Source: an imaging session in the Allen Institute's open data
# Inhibition in the visual cortex of a mouse that quit its task and kept running

This mouse was supposed to lick whenever a picture changed. After about a quarter of an hour it all but stopped, and it spent the hour running 1.7 km instead. Judged by its tongue, it was ignoring the screen. Yet it went on braking when the picture changed, and the inhibitory neurons of its primary visual cortex marked each change as strongly as before.

The running also exposed a division by depth. Many interneurons from about 250 µm below the surface downward followed running speed all the way to a sprint. Those in the top 175 µm cared less about speed. Many of them built up activity while waiting for the next picture, and they rose and fell together for reasons that neither the screen nor the wheel explained.

## The circuit and the experiment

Cortical inhibition comes from several families of interneurons. Other work has shown that parvalbumin (PV) cells mainly inhibit the cell bodies of excitatory neurons, and somatostatin (SST) cells their dendrites. VIP cells inhibit SST cells and can thereby release excitatory neurons. Neurogliaform cells, common near the surface, spread a slow, diffuse inhibition. Along with visual input, these families receive signals about movement and arousal.

Here the calcium indicator jGCaMP8s was targeted to all inhibitory families at once, in one seven-month-old male. The recording holds 770 cells at eight depths from 51 to 378 µm, beneath a patch 400 µm wide, each sampled about 9.5 times a second. The depths run from layer 1 to roughly layer 4. Nothing in the recording identifies a cell's family, so every such assignment below is a guess.

Eight natural pictures, the set used for training, were shown for 250 ms each with 500 ms of grey between. One picture repeated, typically a dozen times, and then changed; a lick within 0.75 s of the change earned water. The hour contained 336 changes and 197 omissions, in which a picture simply failed to appear. Grey screens came before and after, and a short film closed the session. The mouse was moving 94% of the time during the task, at a median 44 cm/s if it ran at the wheel's nominal radius.

Activity is given as percentage change in fluorescence (ΔF/F), which probably understates the responses of dim cells. Each cell lies in a glow from surrounding inhibitory fibres, which can lend it responses that are not its own. A "strict" count is one made with all of that glow subtracted, and is probably an underestimate.

## A change produces a burst, and braking produces a trough

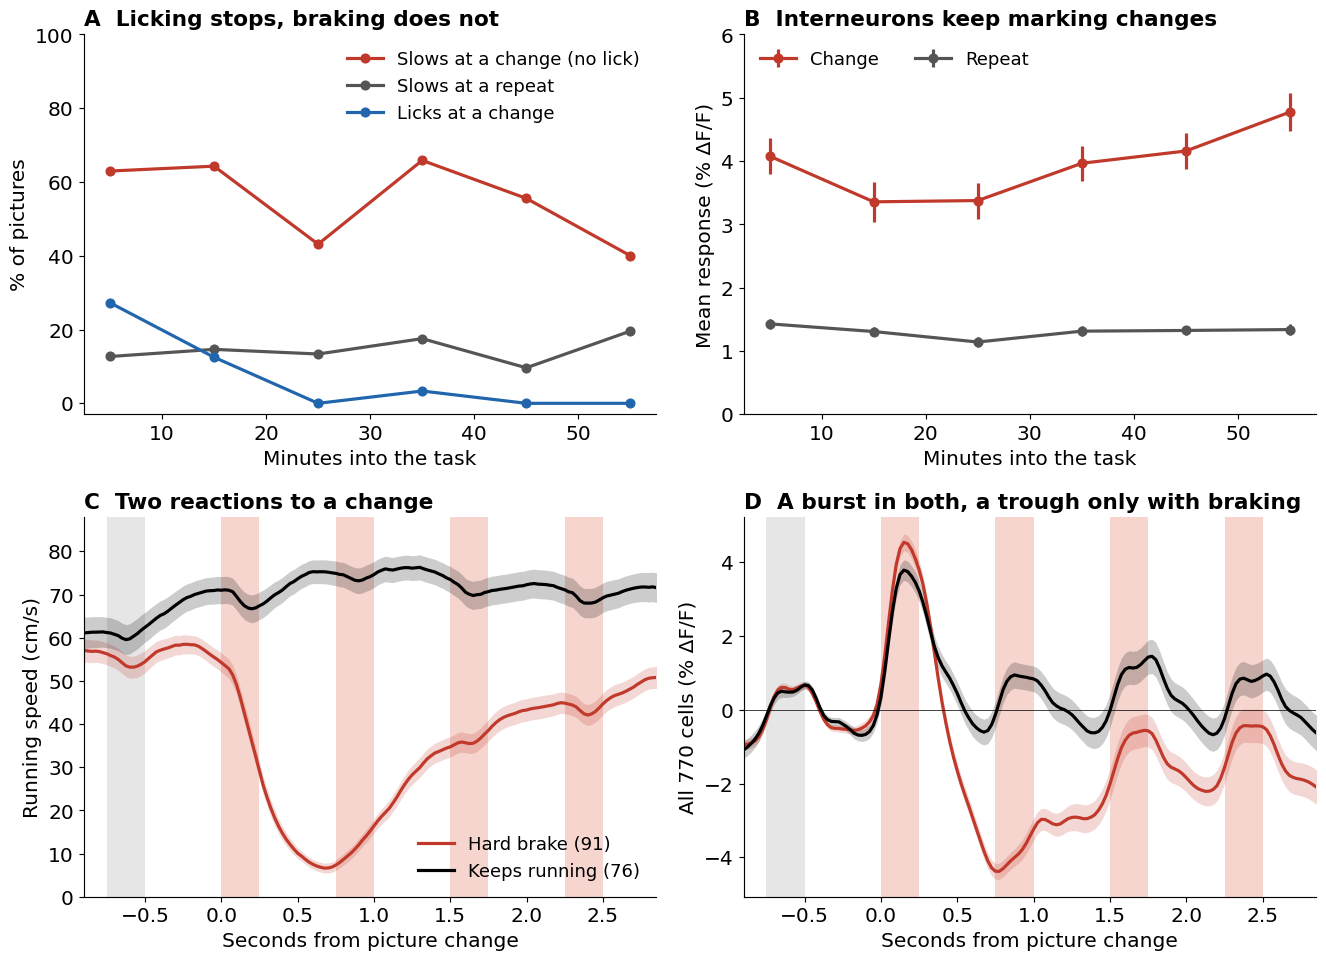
**The change signal outlasted the licking.** In the first 17 minutes the mouse licked in time at 21 of 86 changes, five of which came with free water, and just too late at 14 more. It licked in time at only 2 of the remaining 250 (panel A). In that later period, when the mouse was running, a change still cut its average speed from 69 to 47 cm/s, with no lick within three seconds. It slowed by more than a quarter at 53% of changes, against 15% of repeats. The braking was evident about 0.13 s after the new picture appeared.

The interneurons answered a change with a brief burst averaging 4.0%, three times their 1.3% response to a repeat. In all, 73% of cells responded more to a picture when it was a change than when it was a repeat (31% strictly), and almost none responded less. The burst measured 3.7% in the first 17 minutes and 4.0% afterwards (panel B). On single held-out presentations, the population ranked a change above a repeat 92% of the time, and did so equally well when the mouse did not slow.

The burst said little about what the animal would do. It averaged 4.3% before the mouse lost more than half its speed, and 3.7% when the mouse ran on. With starting speed, time and the pictures involved taken into account, larger bursts went weakly with harder braking (correlation 0.20). Braking ranged from 9 to 37 cm/s depending on the incoming picture, yet the two pictures that slowed the mouse least drew ordinary bursts. The 23 changes with a timely lick drew a slightly larger burst than early misses, but the difference could be chance.

The burst is therefore most likely sensory: a new picture recruits excitatory inputs that have not adapted, and interneurons pool them. Whatever stopped the licking probably lay further along the path to action. Mice in this task are known to slow at changes, typically stopping to lick (Garrett et al., 2020, eLife). Here the slowing survived without the lick. It may be a trained habit or an orienting reflex, and this session cannot tell which.

**The trough after the burst went with the brake.** Averaged over all changes, the burst was followed by about a second of reduced activity, which looks like a circuit recovering from its own response. But the trough appeared only when the mouse slowed (panels C and D, where pink marks the new picture). After 91 hard brakes, activity lay 3.4% below its earlier level, and 477 cells fell reliably (260 strictly). After 76 changes that the mouse ran through, the population stayed level, at +0.1%, and just one cell fell.

Hard brakes at ordinary repeats produced a similar trough, of 2.6%, with no change on the screen. The same cells fell in both cases: the two patterns correlated at 0.90. The likely cause is the withdrawal of an excitatory drive that accompanies running. In a mouse that runs this much, a picture change thus reaches visual inhibition twice, first through the eyes and then through the animal's own reaction.

## Speed has a depth

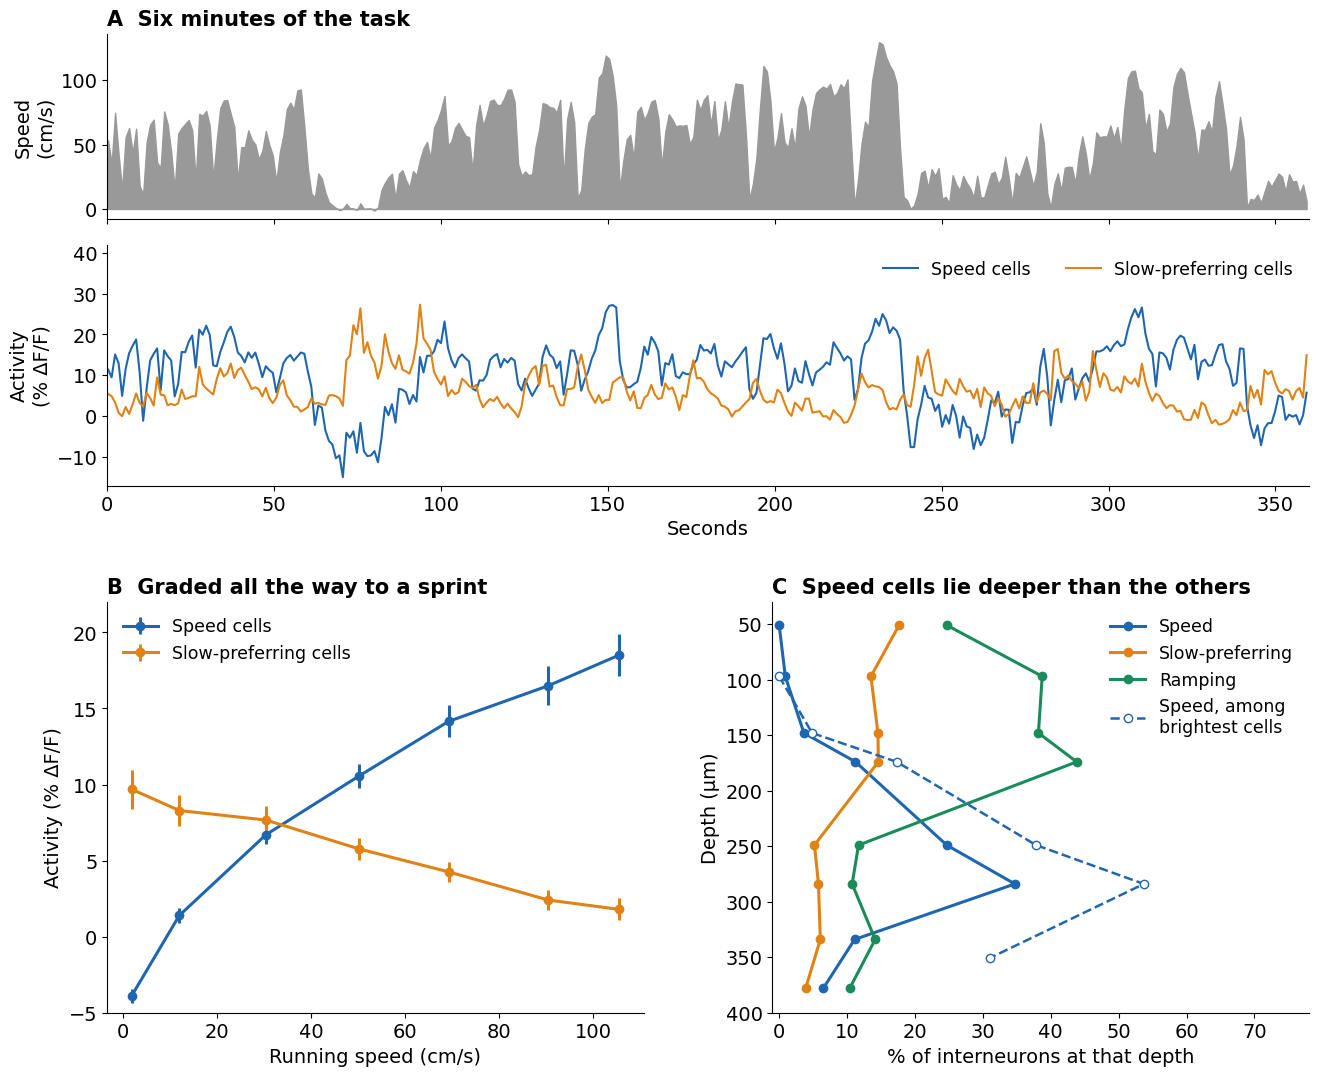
**Deeper interneurons report how fast the mouse runs.** Activity rose with speed in 69% of all cells (56% strictly), usually modestly. In 96 cells, here called speed cells, the second-by-second correlation exceeded 0.4. They made up about a third of the interneurons at 249 and 284 µm, 9% of those below, and 1% of those in the top 150 µm (panel C). Image quality does not explain the contrast with the surface, but it explains much of the drop in the deepest planes, where cells were dim. Among the brightest third of cells, the shares were 47% at 249 and 284 µm, 31% below and 4% in the top 150 µm. The zone of speed cells thus has a clear upper edge but no established lower one.

These cells did more than distinguish running from rest. In stretches of the session not used to select them, their activity climbed from −4% near standstill to about +10% at 50 cm/s and +18% above 100 cm/s (panel B). The curve bent but never flattened. Their fluorescence trailed the wheel by about 0.3 s, some of which is the indicator's own delay. The whole population gave away the mouse's speed with a typical error of 8 cm/s, accounting for 84% of its variance. The relation learned during the task also held on a grey screen and during the film (correlations 0.81 to 0.85), so it does not depend on the flashing pictures.

Fast running can shift the brain through the plane of focus. That would tend to brighten a cell seen from above while dimming the same cell seen from below. In 38 cases where outlines lay directly above one another in neighbouring planes, often probably one cell caught twice, the two views instead agreed about its relation to speed (correlation 0.87).

Speed cells at 249 and 284 µm had slightly larger outlines than their neighbours, 117 against 100 µm², and the cells most tied to speed dipped most sharply just after each picture ended. Locomotion is known to raise activity in PV, SST and VIP cells during visual stimulation, with most PV and VIP cells staying responsive even in darkness (Pakan et al., 2016, eLife). Depth, size and quickness make PV cells a reasonable guess here, though SST cells would also fit, and one survey found PV basket cells less active during running (Bugeon et al., 2022, Nature). Speed cells could inherit their signal from thalamic or local excitatory input, and keep inhibition in proportion to excitation as the animal accelerates.

**A smaller, shallower group does the opposite.** Seventy-seven cells were more active the slower the mouse went. Subtracting the glow can exaggerate such a preference, but about three quarters kept it with none subtracted. They formed 15% of cells above 200 µm and 5% below. Their activity fell from about 10% near standstill to 2% at 90 cm/s. They were sluggish, following the wheel by about 1.4 s, and stood out during long lulls in running (panel A).

Slowing down therefore shifts inhibition from one set of cells to another. The delay could reflect a neuromodulator, a gradual release from inhibition by other interneurons, or simply slower calcium signals. Subtypes that prefer rest are known within the PV, SST and VIP families (Bugeon et al., 2022), so this preference does not identify them. Nor was it fixed. It was present on the opening grey screen but vanished on the closing one, when the mouse mostly stood still. These cells may follow a state that accompanies slowing more than speed itself.

## What the last picture leaves behind

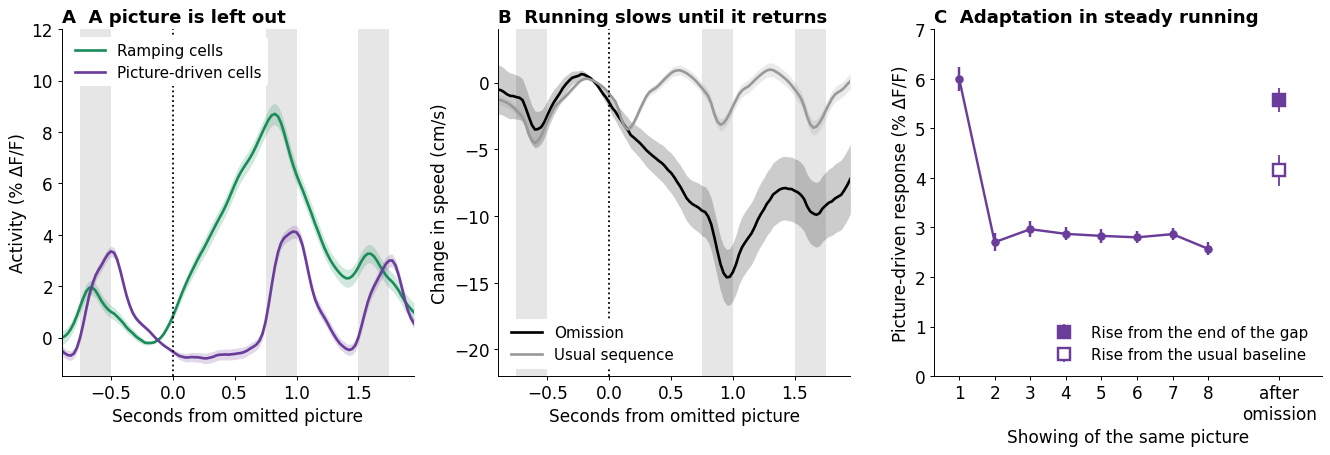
**Superficial cells ramp up until a picture arrives.** When a picture was omitted, 184 cells (24%, a strict count) climbed steadily through the gap, by 6.6% on average, and fell once the next picture came (panel A). They made up 35% of cells above 200 µm and 13% below. The group rose on 93% of omissions, by a similar amount whichever picture was missing.

The climb began about 0.15 s before the picture was due, and it began the same way in every ordinary cycle. An omission therefore did not trigger the ramp; it removed the event that normally cuts the ramp short. This matches VIP cells in mice viewing familiar pictures (Garrett et al., 2020), and many of these cells are probably VIP cells. Here the ramp persisted through some forty minutes with almost no reward. The group was not simply suppressed by pictures, however, since 65% of its cells (35% strictly) also joined the burst at a change.

The legs kept a similar rhythm (panel B). The mouse began easing off about 0.2 s before each picture, lost some 4 cm/s, and sped up again once the picture proved to be a repeat. When none came it kept slowing. After minute 17 an omission took the running mouse from 65 to 51 cm/s on average, and slowed it about as often as a change did; early in the session this effect was weak. Still, the ramp was not a by-product of braking. It reached 7.2% on omissions that the mouse ran through and 4.8% on those with a hard brake. The ramp could be a learned expectation shared with the motor system. It could equally be recovery from inhibition left by the previous picture. With only one rhythm on offer, the two cannot be separated.

**Picture-driven cells adapt in one step and partly recover within a second.** Another 232 cells responded to repeated pictures, by the strict test, and did not ramp. During steady running they gave 5.9% to the first showing of a picture and about 2.7% to the second and later ones (panel C). Adaptation was complete after a single exposure. Across the population, extending a run beyond its minimum of ten showings did not enlarge the next change response (correlation 0.06), and the identity of the outgoing picture had at most a marginal effect. First showings were also more informative: the population identified which of the eight pictures was on the screen 76% of the time at a change and 50% at a repeat.

One omission, which lengthens the grey gap from 0.5 to 1.25 s, restored about half of the lost response. The same old picture then evoked a rise of 5.7% during steady running, but from a level that had sunk during the gap. Measured from the usual baseline it reached 4.2%, midway between a repeat and a true change. The gain was smaller when trials with slowing were included. Part of what looks like a change signal therefore seems to be the response of rested inputs, though a second's rest does not reproduce it in full. Short-term depression of excitatory synapses would behave this way, and a model built on it reproduces neural responses and errors in this task (Hu et al., 2021, PLoS Computational Biology).

## Activity that the screen does not explain

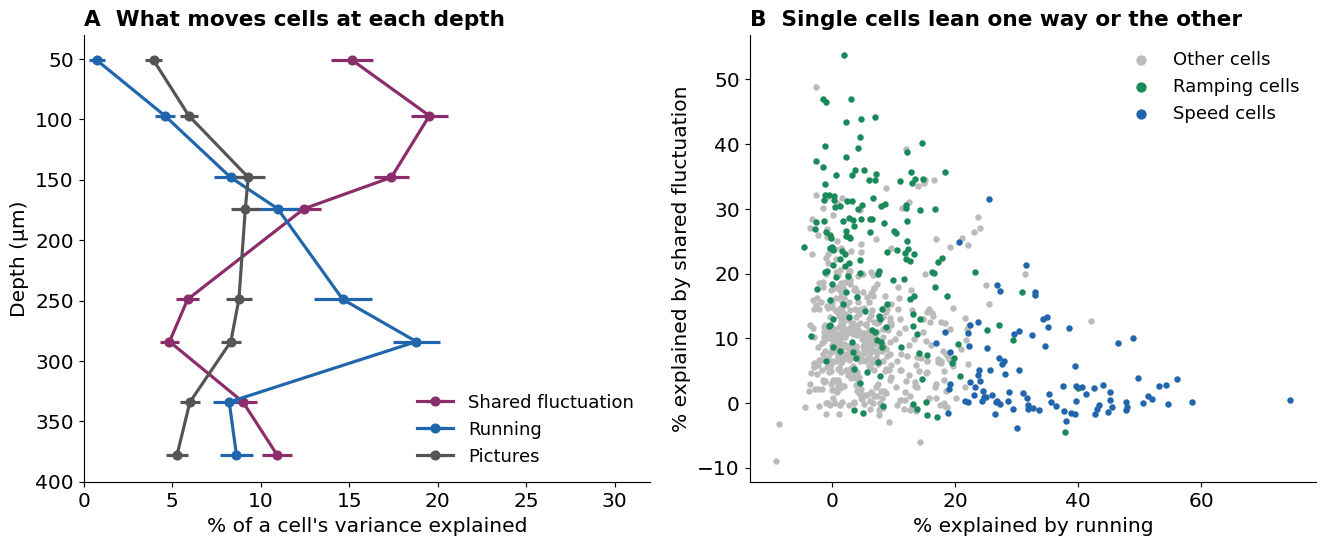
**A shared fluctuation is strongest in the upper layers.** Beyond the effects of pictures, licks and running, interneurons at every depth still rose and fell together, with a time constant of about four seconds. Nearly all of them, 96%, moved in the same direction. Above 200 µm this shared fluctuation explained 16% of the average cell's second-by-second variance, more than the pictures (7%) or running (6%). Below 200 µm running explained 13%, and the fluctuation and the pictures 7% each, although running led only at 249 and 284 µm (panel A). Ramping cells owed 20% of their variance to the fluctuation and speed cells only about 5% (panel B).

An optical cause, such as changing blood volume, may contribute but is unlikely to be the whole story. The surrounding glow carried the fluctuation about equally in the upper and lower planes. With that glow fully subtracted, upper cells still followed it (median correlation 0.30) much more than deep ones (0.11). The superficial ramping cells also fluctuated together while the mouse stood before a blank screen.

Arousal is the natural guess. Cholinergic and noradrenergic axons in cortex track pupil size during both rest and locomotion (Reimer et al., 2016, Nature Communications), and VIP and layer 1 interneurons are well-known targets of acetylcholine. No pupil or eye measurements were available to test this. Against a simple account in terms of alertness, the level of the fluctuation before a change predicted neither the burst (correlation −0.02) nor the braking (−0.07).

**Few well-seen interneurons ignore the screen.** Repeated pictures excited 82% of cells (41% strictly), and the film drove 80% reliably (65% strictly). At most four cells showed no response to pictures, changes, omissions or film. On the strict test that share rose to between 14 and 19%, depending on how a film response is judged. But nine in ten of those cells belonged to the dimmer half of the population, and more than half still varied with running. Among the brighter half, no more than 4% responded to nothing shown. Apparent visual silence here mostly reflects a faint signal, as expected if interneurons pool input from many differently tuned neighbours. Cells that never fired may have gone undetected altogether.

## What this session adds

In this one mouse, inhibition in visual cortex carried three separable signals: a brief visual response that was largest for a new picture, a graded report of speed found mainly from about 250 µm down, and a mostly superficial mixture of waiting and slow shared state. The groups overlap, with 19 cells counting as both speed cells and ramping cells, and they are better seen as tendencies than as types. The visual response and the ramp both continued after the animal stopped working for water. Whether the depth arrangement holds in mice that run less, and which molecular families make it up, remain open.

